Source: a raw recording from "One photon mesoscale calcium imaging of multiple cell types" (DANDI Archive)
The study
One-photon widefield calcium imaging of the dorsal cortex in mice with GCaMP6 in excitatory neurons (imaged awake and anaesthetised) or in PV, SOM or VIP inhibitory interneurons (imaged awake). The collection was made so that cortex-wide activity can be compared across brain states and cell types.

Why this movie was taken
It is one anaesthetised, excitatory-neuron recording of many, not chosen for its content; no stimulus or behaviour is recorded. Both hemispheres are seen from above, front at the top. Left: fluorescence at 470 nm excitation, vessels dark. Right: 470 nm dF/F minus 395 nm (largely calcium-insensitive) dF/F, each against the pixel's median in this clip; brighter means more calcium, black -0.8%, white +1.4%. GCaMP6 reports pooled activity; single cells are not resolved. Each wavelength was taken at 10 Hz; 3 raw frames are averaged per movie frame (about 0.3 s), 200 frames, 0 to 59.7 s, an excerpt of a longer run. The right panel is smoothed, with dim and saturated pixels damped. Motion and bleaching are uncorrected; vessel-shaped changes and flicker outside the brain are residual blood or movement signals. Scale is not reliably recorded; the picture may be mirrored.

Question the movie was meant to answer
How, if at all, does pooled excitatory calcium activity vary over space and time across the dorsal cortex under anaesthesia?

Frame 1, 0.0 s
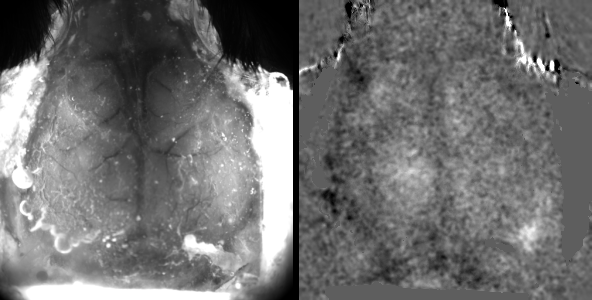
The dorsal cortex of an anaesthetised mouse lies exposed here, its two hemispheres divided by the superior sagittal sinus and crossed by surface vessels, with frontal and motor areas in front, somatosensory areas behind and to the side, and retrosplenial and visual areas at the back. Its excitatory neurons carry GCaMP6, which brightens when spikes let calcium into the cell, so each spot pools many cell bodies, dendrites and axons, weighted toward the upper layers. In other work, recurrent excitation, thalamic input and callosal fibres under anaesthesia make neurons alternate between shared active (up) and silent (down) states, often seen as slow waves that cross the cortex or appear in both hemispheres. With no stimulus recorded, this run asks whether such spontaneous activity occurs here, and where.

At this moment calcium is weakly raised on both sides, highest in medial somatosensory and parietal cortex (about 0.4-0.5% above median in one hemisphere, 0.3% in the other), while lateral and retrosplenial cortex lies closer to its median. This is probably weak shared activity or the tail of an earlier event. A smaller, stronger patch marks the posterolateral edge of the less active hemisphere, near visual cortex; it could be neuronal, but it lies close to the preparation's edge, where residual blood or movement signal is possible. One frame cannot separate these.

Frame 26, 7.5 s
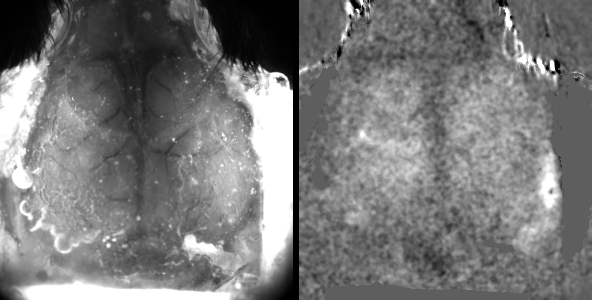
The excitatory networks of both hemispheres alternated repeatedly between raised and low calcium, with no single sustained active state. With steady edges, matching motor areas fell to about 0.5% below median at 0.6 s, recovered by 1.2 s and fell again at 1.8 s, while medial somatosensory cortex dipped less; motor neurons on both sides probably fell silent together through shared thalamic or callosal drive. Wider rises followed at 2.1-2.7, 3.6-3.9, 4.8-5.1, 5.7-6.3 and 7.2-7.5 s, strongest in medial somatosensory and parietal cortex (about 1% at 2.4 and 3.6 s), with near-median or low calcium between them.

Each rise began as the preparation's edges shifted, probably with a breath, and some marked surface vessels, so movement probably inflates the peaks. A neuronal share is still likely, because calcium stayed raised on both sides at 6.3 s after the edges settled.

Now a bilateral rise persists as the edges settle again. One hemisphere's lateral margin, near auditory and temporal cortex, has brightened since 6.3 s, through the 6.6 s low as well, so it may be residual edge signal. The posterolateral patch of 0 s also stayed bright while cortex alternated, which favours the same explanation.

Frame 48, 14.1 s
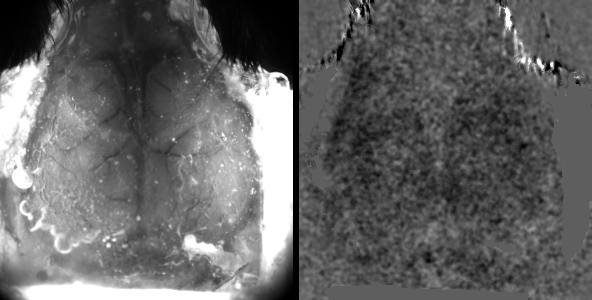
The cortex passed through further alternations and is now in a shallow shared low state, with calcium 0.2-0.3% below median across motor and somatosensory areas of both hemispheres. At 8.7 s, with steady edges, one hemisphere led: its lateral somatosensory cortex was raised by about 0.8%, against 0.3% opposite. Both sides were about 1% up medially at 9.0 s, though with a large edge shift, and near median by 9.3 s.

The clearest change came at 10.2 s, again with steady edges. After a weak rise at 9.9 s, medial somatosensory, parietal and retrosplenial cortex dropped within 0.3 s to 0.3-0.5% below median in matching territories beside a less dimmed midline, while motor and lateral somatosensory cortex stayed slightly raised. Neurons there probably entered a regional down state as recurrent or thalamic drive lapsed. Calcium recovered by 10.8 s, more strongly in the hemisphere that had not led, drifted down by 12.9 s, and rose once more at 13.5 s with an edge shift before the present fall. A delayed blood-volume rise could deepen such dips.

The bright lateral margin held steady at 7.8-8.1 s while neighbouring cortex was at its median, so it was probably not part of these wider events.

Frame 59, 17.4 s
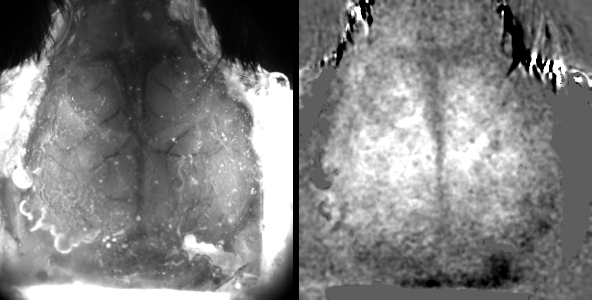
Calcium has risen sharply across both hemispheres after several brief alternations, probably a shared active state whose peak is inflated by movement. It partly recovered at 14.7 s, mainly in one hemisphere's parietal and somatosensory cortex, fell on both sides by 15.3 s, and rose weakly in motor, somatosensory and parietal cortex at 16.2 s. At 16.8 s medial somatosensory and parietal cortex dipped symmetrically to 0.3-0.4% below median, while lateral somatosensory cortex stayed near its median. At 17.1 s, with edges still steady, lateral somatosensory and motor cortex were raised while posterior medial cortex lagged; neurons there had probably re-ignited first, through recurrent excitation aligned by callosal or thalamic input.

Now medial somatosensory cortex is strongest, more than 1% up. The midline sinus stays dark between bright hemispheres, as expected for a signal from cortical tissue, but the edges shift strongly in this step. Raw fluorescence rose by more than 2% against about 1% after subtraction, so much of the brightening was shared with the largely calcium-insensitive channel. A similar shift at 15.6 s came with only a weak cortical rise, so movement alone need not produce an event this large.

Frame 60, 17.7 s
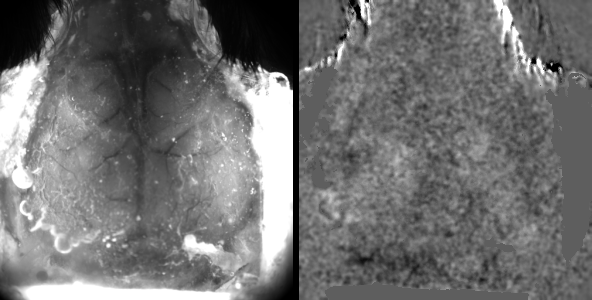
The raised state ended almost as soon as it appeared: within about 0.3 s, calcium fell to near its median across motor and lateral somatosensory cortex of both hemispheres. Only a weak, roughly symmetrical rise of 0.2-0.3% remains in medial somatosensory and parietal cortex, and the sinus no longer stands out because the tissue beside it has dimmed. Excitatory neurons may have stopped firing almost together, as inhibition, adaptation or loss of thalamic drive ended recurrent excitation. No direction of shutdown is resolved.

The preparation's front edges reversed sign in the same step, so part of the peak and of its collapse was probably movement. Speed alone does not decide this. In other work GCaMP6 half-decay ranges from about 0.14 s to over 1 s, depending on variant and mouse line [PMC4177405], and parietal cortex here fell by about 0.8% within 0.3 s at 10.2 s with steady edges. The indicator in this mouse therefore seems able to dim this quickly.

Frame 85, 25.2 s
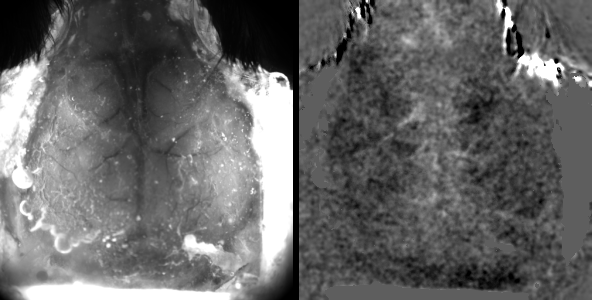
The excitatory networks of both hemispheres kept alternating, with brief bilateral rises between shared lows. Calcium rose at 18.3 s, fell by 18.9 s, recovered weakly in medial somatosensory and parietal cortex at 19.8 s with quiet edges, and was low again at 21.6 s. Rises at 22.5 and 23.4 s were stronger, reaching about 0.7% across motor, somatosensory and parietal cortex at 23.4 s, but both came with large edge shifts and the first lit surface vessels, so movement probably inflates them. At 24.0 s, with the edges settled, both sides reached a deep, nearly symmetrical trough of about 0.4-0.5% beside a midline that dimmed less, as expected if cortical neurons fell silent through lost recurrent or thalamic drive. A weaker rise at 24.3-24.6 s, again with edge shifts, had gone by 24.9 s.

Now lateral somatosensory and motor cortex remain slightly low, while signal has risen along the midline. Medial neurons could be recovering first, but the rise includes thin streaks along surface vessels and coincides with a large edge shift, so blood or movement probably contributes. Slow blood-volume change may also shape the deeper lows.

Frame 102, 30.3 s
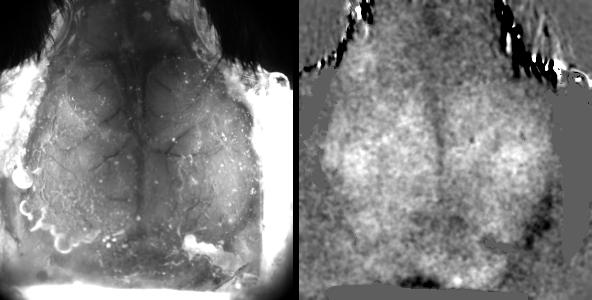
Excitatory neurons in matching lateral somatosensory areas became active first, and calcium has now risen across both hemispheres. Activity was mostly low beforehand: motor and somatosensory cortex was below median at 26.1 s, recovered weakly near the midline at 27.0 s, and fell again by 27.6 s. A weak rise at 28.2 s and a small one-sided lateral focus at 28.5 s both came with edge shifts and had gone by 28.8 s, when cortex was low once more.

At 30.0 s, with steady edges, a small focus stood out in lateral somatosensory cortex of each hemisphere, about 0.2-0.3% above median while medial somatosensory and parietal cortex lay 0.2-0.4% below. Those foci probably re-ignited through local recurrent or thalamic drive, with callosal or thalamic input aligning the sides, and may have seeded the wider recruitment. The same areas are now among the strongest on both sides, retrosplenial cortex joins only weakly, and the sinus stays dark. A large edge shift in this last step probably inflates the peak.

A patch behind the posterior border has brightened steadily since about 28 s through both lows and rises, so it is probably not neuronal. The midline rise of 25.2 s was gone by 26.1 s, weakening the idea that medial neurons were recovering first.

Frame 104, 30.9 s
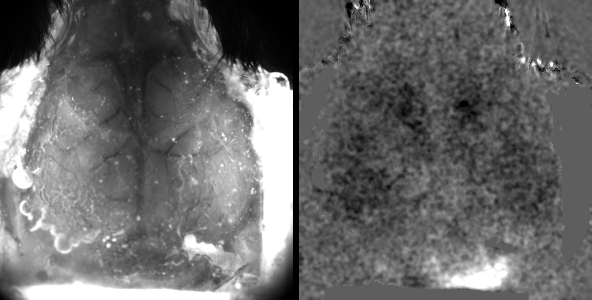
Excitatory networks on both sides dropped out of the raised state within about 0.3 s, then went below median calcium. At 30.6 s only a weak residue of 0.3-0.4% remained in medial somatosensory and parietal cortex, slightly stronger in one hemisphere; the lateral somatosensory areas that had risen first had already dimmed further. Now medial motor and lateral to posterior somatosensory cortex are low in roughly matching places, while tissue along the midline stays nearer median. Recurrent firing probably failed on both sides together, through inhibition, adaptation or lost thalamic drive, leaving a shallow down state.

Like the 17.4 s event, this peak was brief, coincided with a large edge shift, and collapsed as that shift reversed, so movement probably inflated its height and extent. The paired lateral foci that came before the shift still favour a neuronal onset. The trough itself comes with quiet edges, which favours reduced firing, though blood volume may add to it. The patch at or behind the cortical border kept strengthening while cortex dimmed, so it is probably residual blood or movement signal rather than visual cortex activity.

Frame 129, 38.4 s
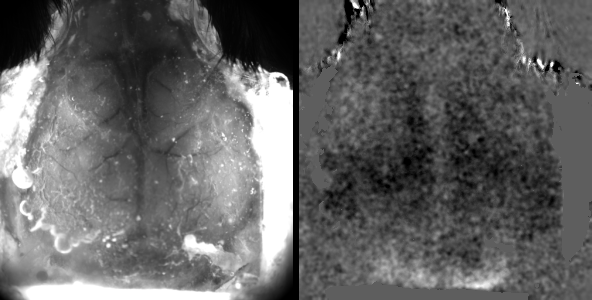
Excitatory networks passed through one strong bilateral active state and a weaker motor one, and are now back in a shared low state. Medial somatosensory and parietal cortex was low on both sides at 32.4 and 33.6 s. Motor and lateral somatosensory cortex rose weakly at 34.2 s, and at 34.5 s lateral motor and somatosensory cortex was raised by 0.8-0.9% at its centre in large matching patches, while midline and posterior cortex stayed nearer median. The edges were still steady, so recurrent or thalamic drive is the likelier cause; the patches lasted to 34.8 s, when the edges shifted, and were gone by 35.1 s.

At 35.7 s lateral somatosensory and parietal cortex was low while lateral motor cortex stayed slightly raised, and at 37.8 s both motor areas rose again by about 0.4% with quiet edges. Calcium then fell within 0.6 s, and medial somatosensory and parietal cortex is now lowest, with little edge shift. Neurons there probably fell silent as drive lapsed, with callosal or thalamic links keeping the sides aligned. Slow blood-volume change could deepen the trough.

Edge shifts at 32.1 and 36.0 s marked thin vessel streaks without such patches. The signal behind the cortex outlasted these alternations while slowly weakening, supporting a non-neuronal source.

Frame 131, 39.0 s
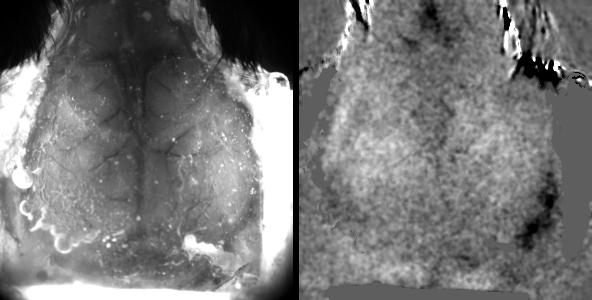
Excitatory networks on both sides left the shared low state and became broadly raised within about 0.6 s, which could be a down-to-up transition as neurons recovered and recurrent or thalamic drive returned. Recovery was uneven: at 38.7 s motor and lateral somatosensory cortex were already near median while medial somatosensory and parietal cortex stayed low. Now lateral and medial somatosensory cortex is raised by about 0.4-0.7% in large matching areas, with motor cortex slightly weaker. The midline, brighter than its flanks in the trough, is now darker than them, as expected if cortical tissue swings around a steadier sinus.

Large edge shifts accompany both steps, and their sign reversed between 38.7 and 39.0 s, so a breath or movement probably inflates this peak, as at 17.4 and 30.3 s. A sharp dark patch along one hemisphere's posterolateral margin has appeared with many earlier edge shifts, including those at 4.8, 17.4, 30.3 and 34.8 s, so it is residual movement or blood signal rather than local silencing.

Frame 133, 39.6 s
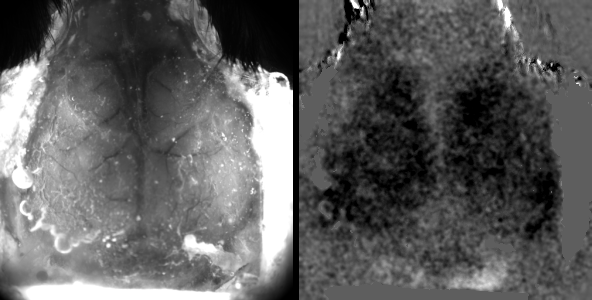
Excitatory networks on both sides fell from the raised state into a deep shared low state within about 0.6 s, probably a down state in which neurons stopped firing together as adaptation, inhibition or lost thalamic drive broke recurrent excitation. At 39.3 s somatosensory cortex was already near its median; now calcium is 0.5-0.6% below it across motor, somatosensory and parietal cortex of both hemispheres, lowest in one hemisphere's motor cortex, while the midline, frontal pole, retrosplenial and most posterior cortex stay nearer median.

The rise did not outlast the large edge shift, so much of the 39.0 s peak may have been movement. The trough is better supported: it deepened as the edges returned to rest, which favours silencing, though blood volume may add depth. The dark posterolateral margin lingers and has a fainter partner opposite, but on one side it repeatedly darkens with edge shifts, so it gives little evidence of early silencing.

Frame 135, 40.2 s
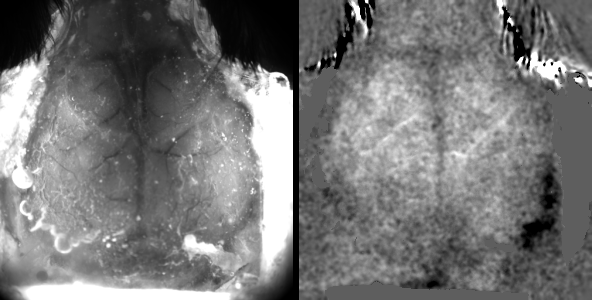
Excitatory networks on both sides left the low state, perhaps unevenly. At 39.9 s, with quiet edges, medial somatosensory and parietal cortex sank to about 0.7% below median, its deepest in this run so far, in matching areas beside a steadier midline, while motor cortex and one hemisphere's lateral somatosensory cortex had recovered by only 0.1-0.2%. By 40.2 s motor and somatosensory cortex were raised by about 0.6-0.7% on both sides and posterior cortex less. Motor neurons may have begun to recover before parietal ones, as when delta waves pass from frontal to posterior cortex in other anaesthetised mice [PMC5648115], but the lead is small and both areas rose in the same step.

The final jump is less secure: it took about 0.3 s, coincided with a large edge shift, and brightened thin streaks along surface vessels, so movement or blood probably inflates it. The posterolateral dark patch is sharp again while neighbouring cortex is raised, as at 39.0 s, which fits an edge artefact. The signal behind the cortex dimmed in this same step, again suggesting a non-neuronal source.

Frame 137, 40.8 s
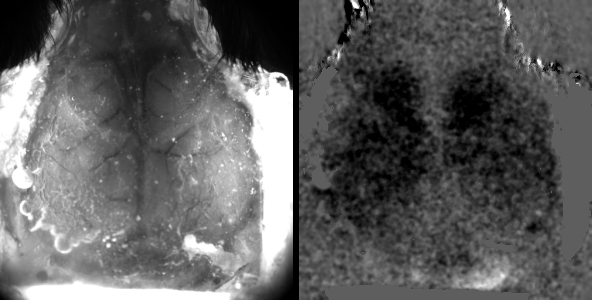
Excitatory networks on both sides fell back into a shared low state within about 0.6 s, with motor cortex slightly ahead. At 40.5 s calcium was about 0.2% below median in matching motor areas while medial somatosensory and parietal cortex lay at median; now the motor troughs are deepest, at 0.6-0.7% below, and the low state reaches somatosensory and parietal cortex, sparing retrosplenial and much of posterior cortex. Motor neurons may have fallen silent first, with lost corticocortical or thalamic drive then spreading the down state, but a 0.2% lead in a single frame is weak evidence of direction.

The first step is ambiguous, because the edges were still shifted and the vessel streaks faded in it, so part of the 40.2 s rise was probably movement or blood. The deepening after 40.5 s ended with quiet edges, favouring neuronal silencing, though blood volume may contribute. The rises at 39.0 and 40.2 s, both with edge shifts, lie 1.2 s apart, which could fit breathing, a slow cortical rhythm, or both. The posterolateral dark patch faded as cortex dimmed, again suggesting an artefact.

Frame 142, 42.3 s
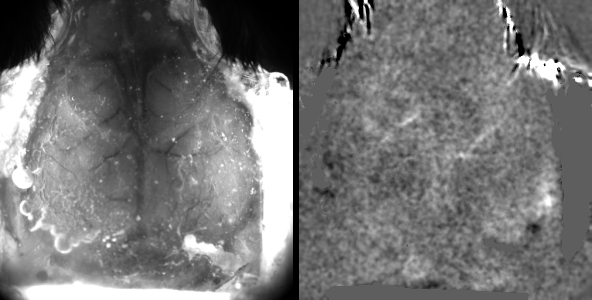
Excitatory networks on both sides left the deep low state and mostly hovered near their median calcium level, without a strong active state. Motor cortex was slightly raised at 41.1-41.4 s while medial parietal cortex lay at its median, but large edge shifts and vessel streaks accompanied both frames. By 41.7 s the edges had settled and motor, medial somatosensory and parietal cortex were all raised by about 0.2-0.3%, so recurrent or thalamic drive probably did return, with no secure order.

At 42.0 s medial somatosensory and parietal cortex fell to 0.2-0.4% below median with quiet edges while motor cortex stayed near its median, probably a shallower, more regional down state. The return to median or slightly above by 42.3 s again came with an edge shift and streaks; such shifts recur about every 1.2 s, making breathing their likelier cause.

A small focus at one hemisphere's lateral to posterolateral margin, visible since 41.7 s, persists through both quiet and shifted edges and through the 42.0 s dip. It lies along the same margin that brightened at 6.6-9 s independently of cortex, so residual blood or movement signal is likelier than local activity.

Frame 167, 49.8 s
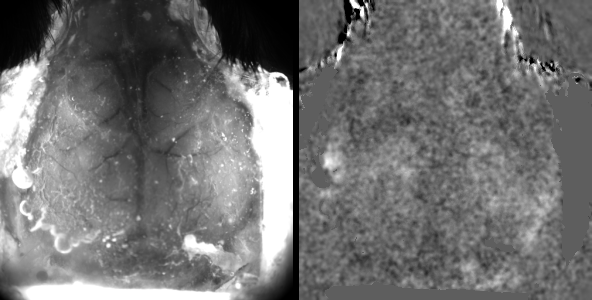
Excitatory networks on both sides passed from repeated low states through a clear bilateral active state, now nearly over. Calcium was low in matching motor and parietal areas at 43.5 s, across cortex at 44.7 and 45.9 s, and medially at 46.8 s; rises at 45.3 and 46.5 s interrupted these lows but came with edge shifts. At 48.0 s, with quiet edges, motor, medial somatosensory and parietal cortex fell to 0.3-0.6% below median on both sides. At 48.6 s motor cortex (0.8%) and lateral somatosensory cortex (0.5-0.9%) rose strongly together, with parietal and retrosplenial cortex joining at 0.4-0.5%. At 48.9 s motor and lateral cortex stayed raised while parietal and retrosplenial cortex had already dropped. The edges stayed quiet from 48.0 to 48.9 s, so recurrent firing probably re-ignited as neurons left the down state.

Parietal and medial somatosensory cortex rose again at 49.5 s as motor cortex declined, and remain weakly raised now. A front-to-back order is possible for this second phase, but a large edge shift accompanied it.

The earlier lateral margin focus strengthened, then faded by about 45.3 s. A focus at the opposite margin, beside bright material, has stayed lit since about 46.2 s through troughs and peaks alike, so it is probably residual signal rather than a seed.

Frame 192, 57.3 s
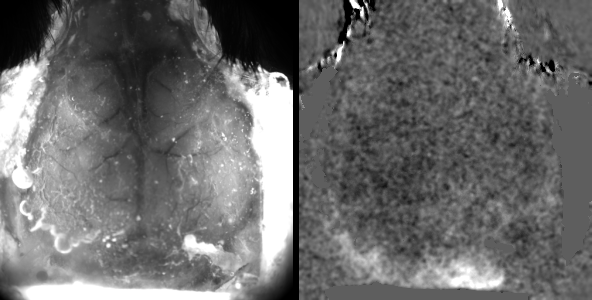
Excitatory networks on both sides alternated again and have slipped into a shallow low state, deepest in one hemisphere's somatosensory and parietal cortex. Motor and somatosensory cortex were low at 50.4 s and raised at 51.0 s, both with edge shifts. At 51.9-52.2 s motor, parietal and retrosplenial cortex was low in matching bands beside a steadier midline.

A front-to-back sequence then unfolded. Motor cortex rose first, by 0.3-0.5% at 52.5-52.8 s with quiet edges, while parietal cortex sank to 0.3-0.5% below median. Motor and lateral cortex peaked at 53.1 s with an edge shift; parietal cortex was raised at 53.4 s as motor cortex declined; motor cortex was low by 53.7 s while parietal cortex was near median or above; and nearly all of it was low at 54.0 s, deepest in motor cortex. Excitation, then silence, probably passed backward through corticocortical or thalamic links; delta waves in other anaesthetised mice travel from motor toward visual cortex [PMC5648115].

The 54.9 s medial rise is less secure, because vessels brightened with a large edge shift. Modest rises at 55.8 and 57.0 s flanked a low at 56.4 s. The lateral focus outlasted earlier active states, then faded as ring-like signal appeared farther back along the margin, so it was probably residual edge signal. The signal behind cortex grew through these cycles, again suggesting a non-neuronal source.

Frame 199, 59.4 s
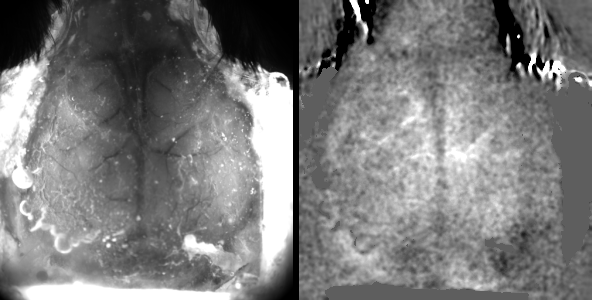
Excitatory networks on both sides left the low state through a modest active state centred on parietal cortex. At 57.6 s one hemisphere's somatosensory and parietal cortex had sunk further, while lateral motor cortex was raised by only about 0.2% in matching areas, a rise that had faded by 57.9 s as calcium neared its median. At 58.2 s medial somatosensory, parietal and retrosplenial cortex were raised by about 0.4-0.6% on both sides of a darker midline, with motor cortex near 0.1%. The edges stayed quiet, so movement explains this poorly, and recurrent firing probably returned there together on both sides. The faint lateral motor signal beforehand is too weak to show front-to-back spread. By 58.8 s only small somatosensory patches remained, imperfectly matched across the midline.

A wide rise of about 0.3-0.4% at 59.1 s, still with quiet edges, suggests that neurons were re-entering an active state. The stronger rise now is less secure: bright streaks trace surface vessels and the edges shift strongly, so movement or blood probably inflates it. The signal behind the cortex kept fading through these rises, again suggesting a non-neuronal source.

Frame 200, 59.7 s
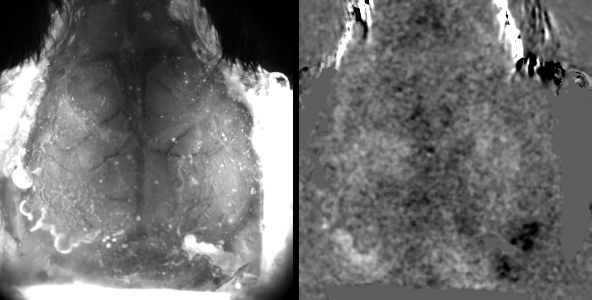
Excitatory networks on both sides lost the raised state within about 0.3 s, leaving calcium only weakly raised in roughly matching somatosensory areas (0.1-0.3%) and at or slightly below median in medial motor, medial parietal and retrosplenial cortex. The vessel streaks vanished and the edge shift reversed in the same step, so much of the 59.4 s rise was probably movement or blood. The lateral remnant could be the fading tail of the active state that began at 59.1 s, but the edges are still displaced, so a residual movement share cannot be excluded.

The medial dimming is not clearly a down state: the midline is low along with its flanks, whereas in the deeper troughs it stayed nearer median. The posterolateral dark patch deepened while cortex dimmed and the edges moved, as in many earlier shifts, and is probably an artefact.

Across this minute, the firmest evidence for spontaneous, roughly bilateral alternation is the changes seen with steady edges, during which homotopic areas stayed closely matched (correlations about 0.9). Their starting areas and order varied, while the fastest, sharpest peaks remain the least secure.

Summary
Excitatory neurons in both hemispheres excite one another through local recurrent, corticocortical and callosal connections and share thalamic input. In other work under anaesthesia, such networks alternate between active (up) and silent (down) states; the calcium changes here are consistent with that, though spikes were not recorded.

Alternation ran through the whole minute, with rises and lows usually lasting under a second. Motor cortex fell on both sides at 0.6 and 1.8 s, and several wider rises followed by 7.5 s. Parietal and retrosplenial cortex dropped together at 10.2 s. Broad rises at 17.4 and 23.4 s were each followed by lows, and activity was mostly low from 25 s until paired lateral somatosensory foci appeared at 30.0 s. Matching lateral motor and somatosensory areas were active at 34.5 s, and deep troughs came at 39.6-39.9 and 40.8 s. Motor, lateral somatosensory and parietal cortex rose from a trough at 48.6 s. Motor cortex led parietal cortex at 52.5-53.4 s and fell before it by 54.0 s. Parietal cortex rose at 58.2 s, and by 59.7 s only weak lateral signal remained.

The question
The movie answers this partly. Pooled excitatory calcium probably does vary: matching motor, somatosensory and parietal areas rise and fall together on both sides, while retrosplenial cortex changes less. With quiet edges, homotopic areas still correlate at about 0.9. The best evidence is at 0.6 s (motor low), 10.2 s (parietal low), 24.0 s (low), 30.0 s (lateral foci), 34.5 s (lateral rise), 39.6-39.9 s (low), 48.0-48.9 s (low, then rise), 52.5-52.8 s (motor rise with parietal low) and 58.2 s (parietal rise). Brief peaks at 2.1-2.4, 3.6, 9.0, 17.4, 23.4, 30.3, 39.0, 40.2 and 59.4 s are insecure in size because they coincide with edge shifts, which account for roughly a fifth to two fifths of the regional variance; 42.3 s shows such a shift marking vessels without a broad active state. Residual blood signal, indicator kinetics and 0.3 s sampling prevent firm measurement of neuronal amplitude, timing or propagation.

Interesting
1. Active states seemed to start in different places: paired lateral somatosensory foci (30.0 s), lateral motor and somatosensory cortex (34.5 s), motor cortex (52.5 s) and parietal cortex (58.2 s). Several sites may be able to trigger recruitment, as shifting burst-onset sites do in isoflurane-anaesthetised rats [PMC7835516]. The 52.5-54.0 s sequence fits the motor-to-visual delta waves of other anaesthetised mice [PMC5648115], but no consistent lead holds across the minute, and a crossing of about 160 ms there would fall within one frame here. Confidence is low to moderate. Faster imaging with multisite electrodes, then focal silencing of a candidate site, would test this.

2. Edge shifts recurred through the whole minute, typically 1.2 s apart, and cortex stepped up at about three quarters of them. Breathing may simply move the tissue, or breathing and a slow cortical rhythm may be coupled. Much of the brightening was shared with the reference channel, so I favour movement for most of it, with low confidence about coupling. Yet some of the clearest active states, at 34.5, 48.6 and 58.2 s, came in gaps between shifts. Simultaneous respiration and electrical recording, with a calcium-insensitive fluorophore control, could separate them.

3. Hemispheres usually changed together but sometimes unequally, as at 8.7 and 57.6 s. Callosal coupling may be flexible, with shared thalamic input keeping broad alignment. Confidence is moderate for the asymmetry, low for the mechanism. Silencing callosal or thalamic neurons while measuring interhemispheric lag and amplitude would distinguish these contributions.

